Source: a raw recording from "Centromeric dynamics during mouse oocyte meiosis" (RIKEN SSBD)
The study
Confocal time-lapses of mouse oocytes in meiosis, concerned with SUMO, PIAS ligases, Sgo2 and PP2A at centromeres, and with centromeric cohesion.

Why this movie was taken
It is one of several recordings of oocytes expressing a dominant-negative PIAS tethered to kinetochores through CENP-C. Here the linker is, by its name, a non-cleavable Rec8 fragment (mNeonGreen-PIAS(dn)-Rec8f(nc)-CENP-C); sister recordings use a cleavable one. Left panel: fluorescence, maximum projection of 10 planes 2.6 µm apart; green is mNeonGreen on the fusion, magenta is H2B-mCherry (chromosomes). Right panel: transmitted light, middle plane only, so the two panels do not cover the same depth. Field 30 µm, 0.119 µm per pixel. 147 frames about 6.02 min apart, 0 to 879 min; no clock is printed. The stage at the first frame is not recorded. 29 frames are missing and black. Jumps of the whole field are probably microscope re-centring. Images are smoothed, gamma 0.8, with one fixed contrast per channel for this movie, so a weak channel can show mostly background; bleaching is uncorrected.

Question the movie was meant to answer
In an oocyte carrying the non-cleavable tether, where and when is the fusion seen, and how do the chromosomes behave over time? The wording is inferred from the record.

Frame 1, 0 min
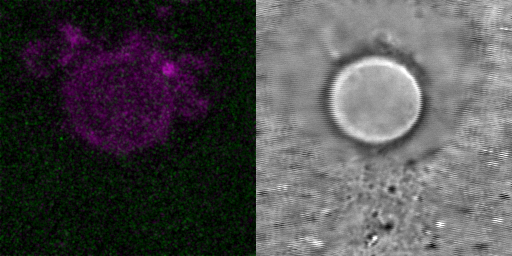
This is a mouse oocyte still in prophase I arrest, its nucleus (the germinal vesicle) intact. The smooth sphere, roughly 10 µm across, is the nucleolus; clear nucleoplasm surrounds it and gives way to granular cytoplasm along one side. H2B-mCherry marks chromatin wrapped around the nucleolus, with irregular clumps extending outward and one compact bright focus, possibly a chromocentre of clustered centromeric heterochromatin. This resembles the surrounded-nucleolus state that, in other work, accompanies transcriptional silencing and readiness to resume meiosis. No individual bivalents are resolved.

Normally, Cdk1 activation dissolves the envelope, the chromosomes condense into bivalents and a spindle aligns them. At anaphase I, separase cleaves Rec8 cohesin on the arms, while Sgo2 and PP2A protect centromeric Rec8 so that sister chromatids stay paired until meiosis II.

The fusion should bring dominant-negative PIAS to kinetochores through CENP-C, probably to disturb SUMO modification there. With a non-cleavable Rec8 linker, separase should be unable to detach it, so interference could persist past anaphase I. The cleavable version should be released, helping separate early from late requirements. For now mNeonGreen shows no centromeric foci above noise: the fusion may be scarce, not yet accumulated, or too dispersed to detect.

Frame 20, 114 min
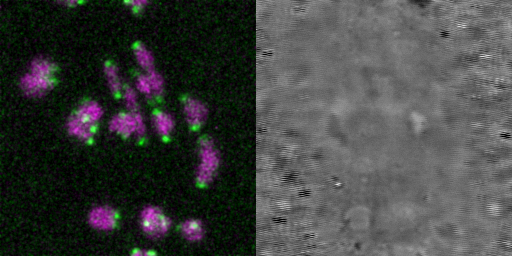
The oocyte has resumed meiosis and reached prometaphase I. By 18 min the large nucleolus is gone and the chromatin shell has collapsed inward, so the germinal vesicle has probably broken down as Cdk1 activity rose. H2B-mCherry chromatin then condenses into a tangled cluster by 36 min and into distinct bivalents by about 60 min, which spread apart until some leave the field.

The fusion already marks a few small foci on chromatin at 18 min, and these brighten and multiply until they are strong by 36 min. It probably gained access to centromeres once the envelope opened, although new translation or tighter centromere packing could contribute. The foci persist at chromosome ends, where mouse centromeres lie, so the CENP-C tether appears to work.

By 114 min several bivalents are elongated, with foci at opposite ends, suggesting that microtubules (unlabelled here) are pulling homologous kinetochores apart while arm cohesion and chiasmata hold. Others remain scattered, with no common plate. This is ordinary early prometaphase, so no PIAS defect can yet be inferred.

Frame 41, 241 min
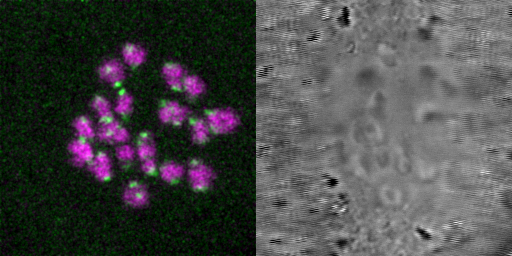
The chromosomes have gathered into one group, but the oocyte has still not formed an obvious metaphase I plate. At 132-157 min, several bivalents lie nearly parallel, up to about 7 µm long with fusion foci at opposite ends. This implies a shared spindle axis and bipolar pulling resisted by chiasmata and arm cohesion. The outlying bivalents then come inward, mostly between 181 and 217 min, forming a loose cluster roughly 20 µm across.

By 241 min most bodies are rounder, about 3 µm wide. Pulling may have weakened, or the spindle may have tilted toward the viewer, so that stretched bivalents are seen end-on and a plate face-on; the projection cannot separate these. Roughly 20 bodies remain, as expected for intact bivalents, so widespread homologue separation is unlikely.

The fusion stays at centromeres, though its foci are dimmer. Bleaching, reduced loading or changed depth could explain this; separase cleavage should not, given the non-cleavable linker. Slow alignment is not yet evidence of a PIAS effect.

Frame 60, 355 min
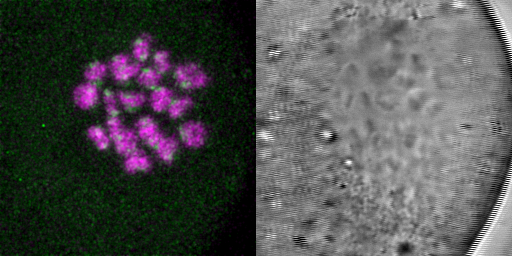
The oocyte is still in late prometaphase or metaphase I, holding its bivalents together while it packs them more tightly. The group shrinks from about 20 to 16 µm across, mostly by 301 min, then the bivalents shuffle and re-tilt without settling into an edge-on plate. Roughly 18-20 bodies remain, with no separation into two sets, so arm cohesion probably persists. The roundish bodies in a disc, a few lying obliquely, would fit a spindle seen nearly end-on, though incomplete alignment remains possible.

The chromosomes also end up nearer the cortex: their centre was about 20 µm from the nearest visible edge and is about 13 µm by 319 min, then changes little. This could be early spindle migration, which is actin-driven in other mouse oocytes, or partly oocyte rotation.

The fusion remains on chromosomes, but its foci are weaker and more diffuse, as bleaching, end-on viewing or gradual loss could explain. Remaining in meiosis I roughly 5.5 hours after germinal vesicle breakdown is normal, so no PIAS effect is evident.

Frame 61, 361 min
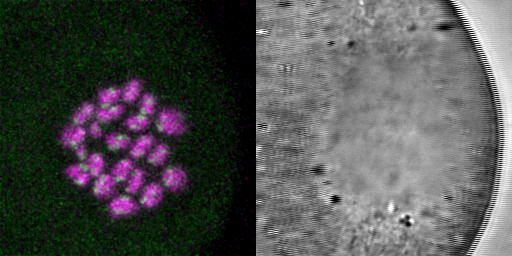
The oocyte still holds its bivalents as one group in late prometaphase or metaphase I, and the spindle keeps adjusting them locally. The group stays about 16 µm across and keeps its overall layout, while several bodies that overlapped now stand apart, bringing the count to about 20-21 with two small ones. Small turns or shifts in depth would explain this. The central bivalent still carries fusion foci on opposite sides, so its homologues are probably joined. An end-on anaphase could hide in this projection, but nothing here indicates one.

The middle transmitted plane no longer cuts the chromosomes, yet it shows a smooth, organelle-poor zone in their place. That would fit a section through the spindle above or below them, modestly supporting the end-on view. The field and focus jumped, so the group's displacement is probably not spindle migration; its distance to the cortex stays near 13-14 µm. The fusion remains weakly at centromeres.

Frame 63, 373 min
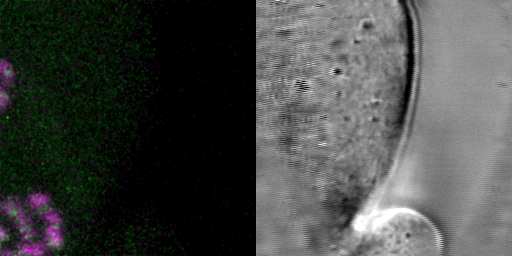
The oocyte has probably entered anaphase I. At 361 min it held about 20 bodies. By 367 min H2B-mCherry resolves roughly 30 smaller ones within a slightly wider outline, as expected if homologues had parted along a near-vertical spindle and the two sets overlapped in projection, which supports the earlier end-on view. By 373 min a few chromosomes lie about 9 µm from a second, ring-like group, a span too wide for the former single cluster. The field has jumped and cuts off both groups, so neither can be counted and scattering is not excluded.

Separase has presumably cleaved arm Rec8. The non-cleavable linker belongs to the fusion and evidently does not hold homologues together. Fusion foci are about as strong on the smaller bodies at 367 min as on the bivalents before, and remain weakly on chromosomes at 373 min. They are thus not lost at once when separase should be active, as expected for a resistant tether.

A rounded bulge now meets the oocyte surface near the lower group. It could be a forming first polar body, but no chromosomes are seen inside it. Sister separation cannot be judged.

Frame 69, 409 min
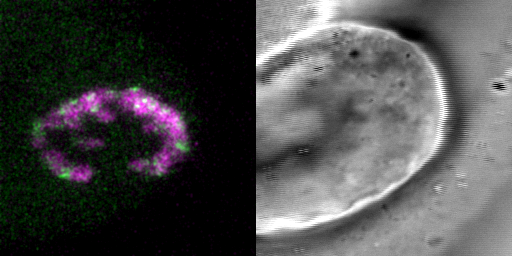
The oocyte completes its anaphase I movement and appears to be extruding a first polar body. From 373 to 379 min the clear gap between the two chromosome sets widens from about 9 to 20 µm, and a cleft indents the surface between them, which makes simple scattering unlikely. By 385 min the cleft runs across the visible field, probably a cytokinetic furrow setting off a lobe about 24 µm across. The set in view lies within this lobe's outline in projection, so it is probably the polar-body set; the other has left the field and neither can be counted.

These chromosomes merge into a hollow ring about 14 µm wide at 397 min. By 409 min it looks flatter, about 18 by 11 µm, and open on one side, from tilting or real spreading. They are not compacting.

The fusion's foci are now clear, mostly along the ring's outer rim. Centromeres therefore retain it after homologue separation, as expected if separase cannot cut the linker. Sister cohesion remains unresolved.

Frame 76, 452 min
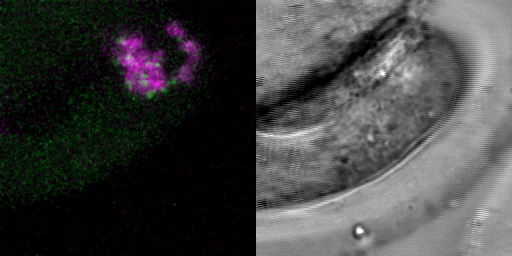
The first polar body's chromosomes have probably lost the ordered ring left by anaphase I without forming a stable plate. The open ring turns by 421 min into a curved band about 17 µm long, with many fusion foci on its convex side, away from the oocyte, as expected if centromeres had led the poleward movement. By 446 min chromosomes form a string at least 19 µm long inside the lobe. At 452 min an irregular clump about 10 µm across, with a small loop, lies near its junction with the oocyte. Folding, tilting or a weakened spindle could explain this, but gaps and changing depth leave open that it is the oocyte's own set. Chromatin stays condensed, with no sign of a nucleus.

The cleft becomes a narrow, folded boundary, so cytokinesis has probably progressed, though closure is not shown. The fusion dims after 421 min but persists as weak foci. Sister separation remains unresolved.

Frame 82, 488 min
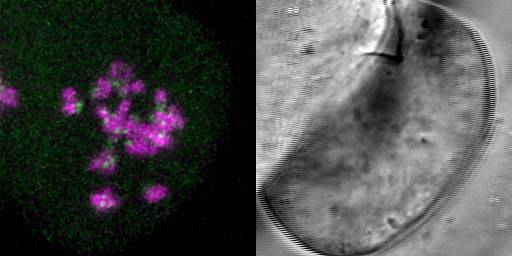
The first polar body's chromosomes are dispersing through its cytoplasm, probably because no stable spindle holds them together. They stretch into a string about 25 µm long along the lobe at 458 min, then form a bent cluster with trailing pieces at 464-470 min. By 488 min they form a loose group about 11 µm across, with several bodies lying apart. Chromatin stays condensed, with no sign of a nucleus. Spindle loss in a discarded cell could produce this without any PIAS effect.

From 458 min further chromosomes appear across the boundary, probably part of the oocyte's set. This makes it likelier that the 452 min clump belonged to the polar body. The oocyte's pieces are cut off, so a metaphase II plate cannot be judged.

The lobe now meets the oocyte at sharp corners, consistent with advanced cytokinesis, and seems large for a polar body. Fusion foci persist in it nearly two hours after anaphase onset and are somewhat clearer than at 452 min, as expected for an uncut tether, although less depth could sharpen them too. Whether the isolated bodies are paired or single sisters remains unresolved.

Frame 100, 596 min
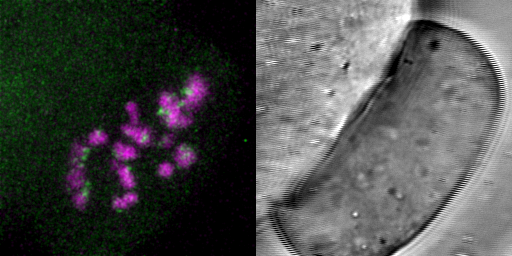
The first polar body's chromosomes keep shifting and are now more widely dispersed, probably because no stable spindle gathers them. A compact clump with scattered outliers persists at 524-560 min, then breaks up by 578 min. At 596 min roughly a dozen bodies or small groups lie along the lobe over about 21 µm. Chromatin stays condensed, with no sign of a nucleus.

The lobe now has a sharp, nearly straight border with the oocyte, and mNeonGreen haze is stronger in the oocyte, whereas at 488 min it was more even. This suggests that the two cytoplasms exchange little and cytokinesis is nearly or fully complete, although a change of depth could contribute.

The fusion keeps clear foci, some at one end of rod-shaped chromosomes (524 min), as expected for an uncut tether at telocentric centromeres. Body sizes vary, but overlap prevents a count, so early sister separation is neither shown nor excluded. The oocyte's own set is out of view, leaving its metaphase II state and any PIAS effect untested.

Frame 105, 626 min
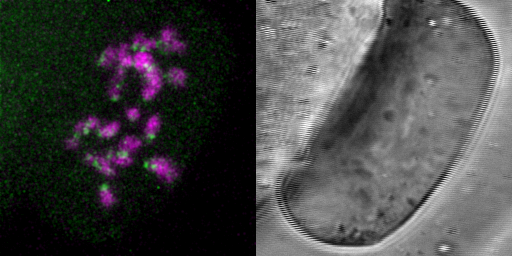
The first polar body's chromosomes keep reshuffling without forming a plate or nucleus. After crowding toward the middle at 608 min, by 626 min they have opened into an arch of touching bodies and a looser set of separate ones. Their overall spread is still about 21 µm, so this is rearrangement more than further dispersal. Positions change too much within 6 min to follow individual chromosomes. Residual microtubules or cytoplasmic flow probably move them, but neither is labelled.

Roughly 17-20 bodies can now be distinguished. That fits mostly paired-sister dyads coming apart from one another (20 expected) better than complete sister separation (about 40), although overlap could hide some singles. One large chromosome carries two fusion foci about 1 µm apart at one end, as paired sister centromeres might; others show one terminal focus. The foci point in different directions, arguing against a common spindle axis.

The fusion therefore remains centromeric more than four hours after anaphase onset. Its haze is still stronger in the oocyte, supporting separated cytoplasms.

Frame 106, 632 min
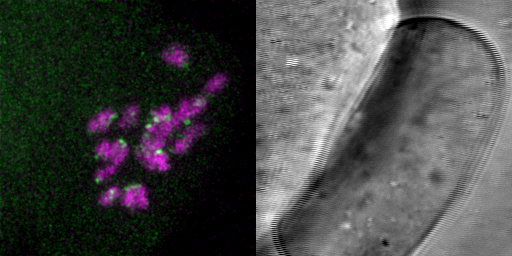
The first polar body's chromosomes rearrange again within one 6 min interval, still without forming a plate or nucleus. The arch seen at 626 min is gone. A chain of touching chromosomes now runs obliquely through the set, with smaller groups beside it and two bodies standing apart toward the end of the lobe that has come into view. The whole set still spans about 21 µm, so this is reshuffling rather than gathering. Roughly 14-17 bodies can be distinguished. Overlap probably explains the lower count, which still offers no sign of wholesale sister separation.

The field jumped, but relative to the lobe outline the chromosomes may also have moved a few micrometres from its lower end, perhaps by cytoplasmic flow or lobe rotation.

The fusion remains at chromosome ends and margins. One large body carries a row of foci about 2 µm long along one edge, so it may be more than one chromosome. Both lobe ends now meet the oocyte at sharp corners, and the border shows paired lines, consistent with two apposed membranes, although diffraction could mimic these.

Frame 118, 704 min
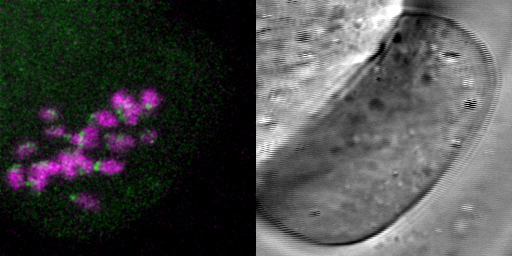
The first polar body's chromosomes briefly string out along the lobe, to at least 27 µm at 656 min, then draw back together to about 20 µm by 704 min. By then they form a loose oblique band of roughly 16-18 bodies. Terminal fusion foci point in different directions and no plate forms, so this still looks like drifting without a working bipolar spindle; flow, rotation of the lobe or residual microtubules could move them.

The count and a body with two foci about 0.9 µm apart (692 min) fit paired sisters, but rods with one terminal focus and two very small bodies at 656 min leave some single sisters possible. The fusion thus stays centromeric more than five hours after anaphase onset.

The lobe's visible end rounds out and its border tilts, probably from turning or relaxation. A dark slit develops along part of the border, perhaps a gap between apposed membranes. At 692 min one chromosome shows about 12 µm inside the oocyte outline, probably from its own set, still too little to judge metaphase II.

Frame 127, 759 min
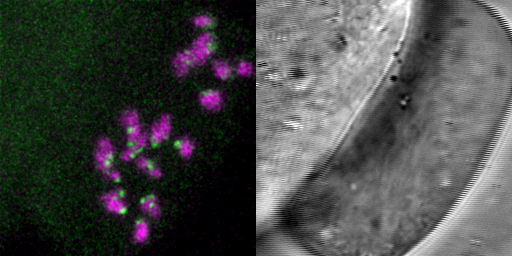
The first polar body's chromosomes first gather, then spread along the lobe and form two loose, unequal groups, still without a plate or nucleus. They are about 18 µm across at 710-728 min and 26-30 µm from 735 min on. By 759 min about six bodies lie some 6 µm from roughly 11 others. The unequal groups lack mirrored centromeres, so this is probably drift rather than a second anaphase. The lobe lengthens into a crescent against the oocyte and may carry them with it.

Fusion foci sometimes converge locally, with chromosome arms pointing outward (741-759 min). Small microtubule asters could gather centromeres this way, but chance overlap could too. About 17 bodies still suggest mostly paired dyads; two foci 2 µm apart on one body could be parting sisters or two chromosomes.

The dark slit at the border gives way to a smooth curve, so the membranes may be closely apposed, or focus changed. Chromatin at the edge of view within the oocyte outline (710-722 and 747 min) is probably its own set, still unreadable.

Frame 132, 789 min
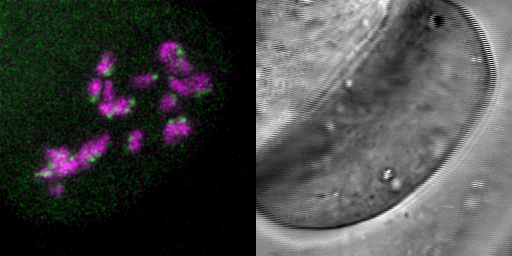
The first polar body's chromosomes mix again instead of completing a division. The two unequal groups of 759 min are no longer distinct by 765 min, and a new gap at 771 min also disappears, which strengthens the reading of drift over a second anaphase. The chromosomes string out along the lobe, reaching the edge of view at 777 min, then regather into a loose open arrangement of about 17-18 bodies by 789 min. The lobe's border with the oocyte tilts at the same time, so rotation or reshaping of the lobe probably carries them along.

Fusion foci persist at chromosome ends about seven hours after anaphase onset, as expected for an uncut tether. They bunch in places (777-783 min) but not lastingly, giving little support to stable asters. The steady count still argues against wholesale sister separation, though overlap hides singles.

The mNeonGreen haze still falls to about half on crossing from the oocyte into the lobe, as it did at 596 min, so it continues to support separated cytoplasms. The difference in thickness between oocyte and lobe could add to the drop. No chromosomes are resolved inside the oocyte outline, so metaphase II remains untested.

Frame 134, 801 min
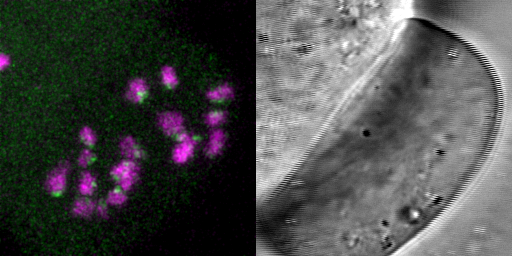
The first polar body's chromosomes disperse again without forming a plate or nucleus. The crowded clump at one end of the lobe at 789 min has opened into separate bodies, while the whole set still spans about 24 µm, so touching chromosomes have come apart from one another rather than scattering further. Roughly 16-17 bodies lie in two loose, unequal groups. A similar split vanished within minutes after 759 min, so drift remains likelier than a second anaphase, and the count still fits mostly paired sisters, with hidden singles possible.

The fusion keeps foci at chromosome ends and margins, pointing in different directions, as expected for an uncut tether without a shared spindle axis. The lobe again meets the oocyte at a sharp corner along a steeper, nearly straight border, so it has probably turned or reshaped, which could help carry the chromosomes.

One compact chromatin body shows about 10 µm inside the oocyte outline, probably from its own set; metaphase II remains unreadable.

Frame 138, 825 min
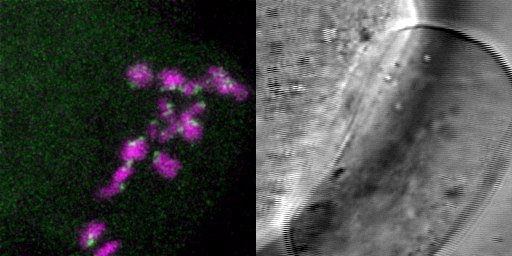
The first polar body's chromosomes keep reshuffling without a plate or nucleus. The two loose groups of 801 min mix by 807-813 min, an arch forms at 819 min, and by 825 min an irregular chain runs along the lobe. Two bodies at its far end stand about 6 µm from the rest, and the span is at least 25 µm. No split lasts, so drift carried by cytoplasmic flow or lobe reshaping still fits better than a second anaphase.

Fusion foci persist at chromosome ends and margins in the lobe, in varied orientations. About 15-17 bodies fit mostly paired sisters, but slim rods with one terminal focus lie beside much bulkier chromosomes. Two parallel rods at 819 min, about 2 µm apart with foci at the same end, could be parting sisters or neighbouring dyads.

The oocyte's own set shows one whole body at 807-813 min and, at 819 min, two about 11 µm apart at the edge of view. This hints at a spread-out set, but cropping could also show only the margins of a plate. The whole body carries no clear fusion focus, although its H2B signal is as strong as in the lobe at 813 min. The fusion may therefore be lost or diluted at the oocyte's centromeres, or the centromeres may be poorly placed for detection.

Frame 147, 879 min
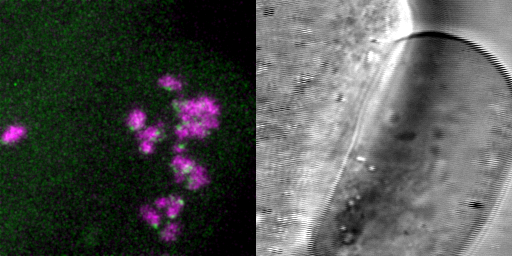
The first polar body's chromosomes end the recording still condensed and drifting, with no lasting plate, division or nucleus. They cluster into a ring about 12 µm wide at 861 min, with others left several micrometres away, but the ring has opened into a string by 867 min. At 879 min a dense clump about 5 µm wide sits among smaller groups, and the set spans about 20 µm. Such short-lived shapes again favour drift over a spindle. Roughly 16-17 bodies still fit mostly paired sisters, with hidden singles possible.

The fusion remains in centromeric foci in the polar body more than eight hours after anaphase I began, as expected for an uncut tether. The oocyte's own visible chromosomes carry at most one faint focus, although their H2B signal is at least as strong, so persistence cannot be assumed there. Turnover or dilution in the larger cytoplasm could explain the difference, as could centromere orientation in so few bodies.

Two bodies of the oocyte's set lie about 7 µm apart at 849 min, 4-5 µm at 855 min and 3-4 µm at 861 min, touch at 867 min, and a single elongated body remains from 873 min. They may be drawing together on a spindle or merely passing in projection. The rest is cropped, so metaphase II alignment remains unknown. Without a control, no chromosome behaviour here can be assigned to PIAS inhibition.

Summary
At 0 min the oocyte is in prophase I arrest, with H2B-mCherry chromatin around its nucleolus. The nucleus has probably broken down by 18 min, and distinct bivalents appear by about 60 min. Parallel, stretched bivalents at 132-157 min imply bipolar spindle pulling resisted by chiasmata and arm cohesion. The bivalents gather by 241 min and pack into a disc about 16 µm wide by 361 min, probably a spindle seen nearly end-on.

Bodies multiply to roughly 30 at 367 min, and two sets move apart to about 20 µm by 379 min. This is probably anaphase I, with separase presumably cutting native Rec8 on the arms. A cleft then sets off a large lobe, the likely first polar body, whose border is sharp by 596 min.

The set in the lobe loses its ring shape after about 421 min and drifts, condensed, until 879 min without a lasting plate, division or nucleus. Its roughly 16-18 bodies fit mostly paired sisters. The oocyte's own set stays largely out of view.

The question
The movie answers this partly. No centromeric foci are detectable at 0 min; the first appear by 18 min and are strong by 36 min. They weaken gradually between about 241 and 361 min and persist through anaphase I. In the polar body they last to 879 min (596, 759 and 879 min), but the few oocyte chromosomes in view show little or none (807-879 min). Persistence in the polar body fits an uncut tether; the oocyte, where it matters most, does not clearly show it. In two sister oocytes with this tether and one with the cleavable version, foci on the set kept in the oocyte also weaken strongly after anaphase I, so linker cleavage alone may not decide what remains.

Chromosome behaviour is clear through congression and probable homologue separation (361-379 min), so the fusion did not block anaphase I. Afterwards only the polar-body set can be followed. Metaphase II alignment in the oocyte and sister cohesion remain unresolved, and without an oocyte lacking dominant-negative PIAS no PIAS effect can be assigned.

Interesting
1. Late in the movie the polar body's chromosomes keep fusion foci while the oocyte's visible ones barely do. Exchange or degradation in the oocyte's cytoplasm, or unfavourable centromere orientation, could explain it. Confidence in the difference is moderate, since only one or two oocyte chromosomes show at a time; in any cause it is low. Whole-oocyte volumes with a second centromere marker would test it.

2. The fusion's foci dim before anaphase I but are clear again at 409 and 759 min. Bleaching alone cannot explain recovery; fresh loading, tighter centromere packing or reduced depth could. Confidence in the change is moderate, in any cause low. Depth-corrected intensity, with photobleaching recovery, would test it.

3. The polar-body chromosomes keep rearranging for hours, and the lobe's shape changes with them at times. Cytoplasmic flow, reshaping or residual microtubules could move them. Confidence in drift is fairly high, in its cause low. Labelling tubulin and applying nocodazole or cytochalasin after extrusion would separate these.

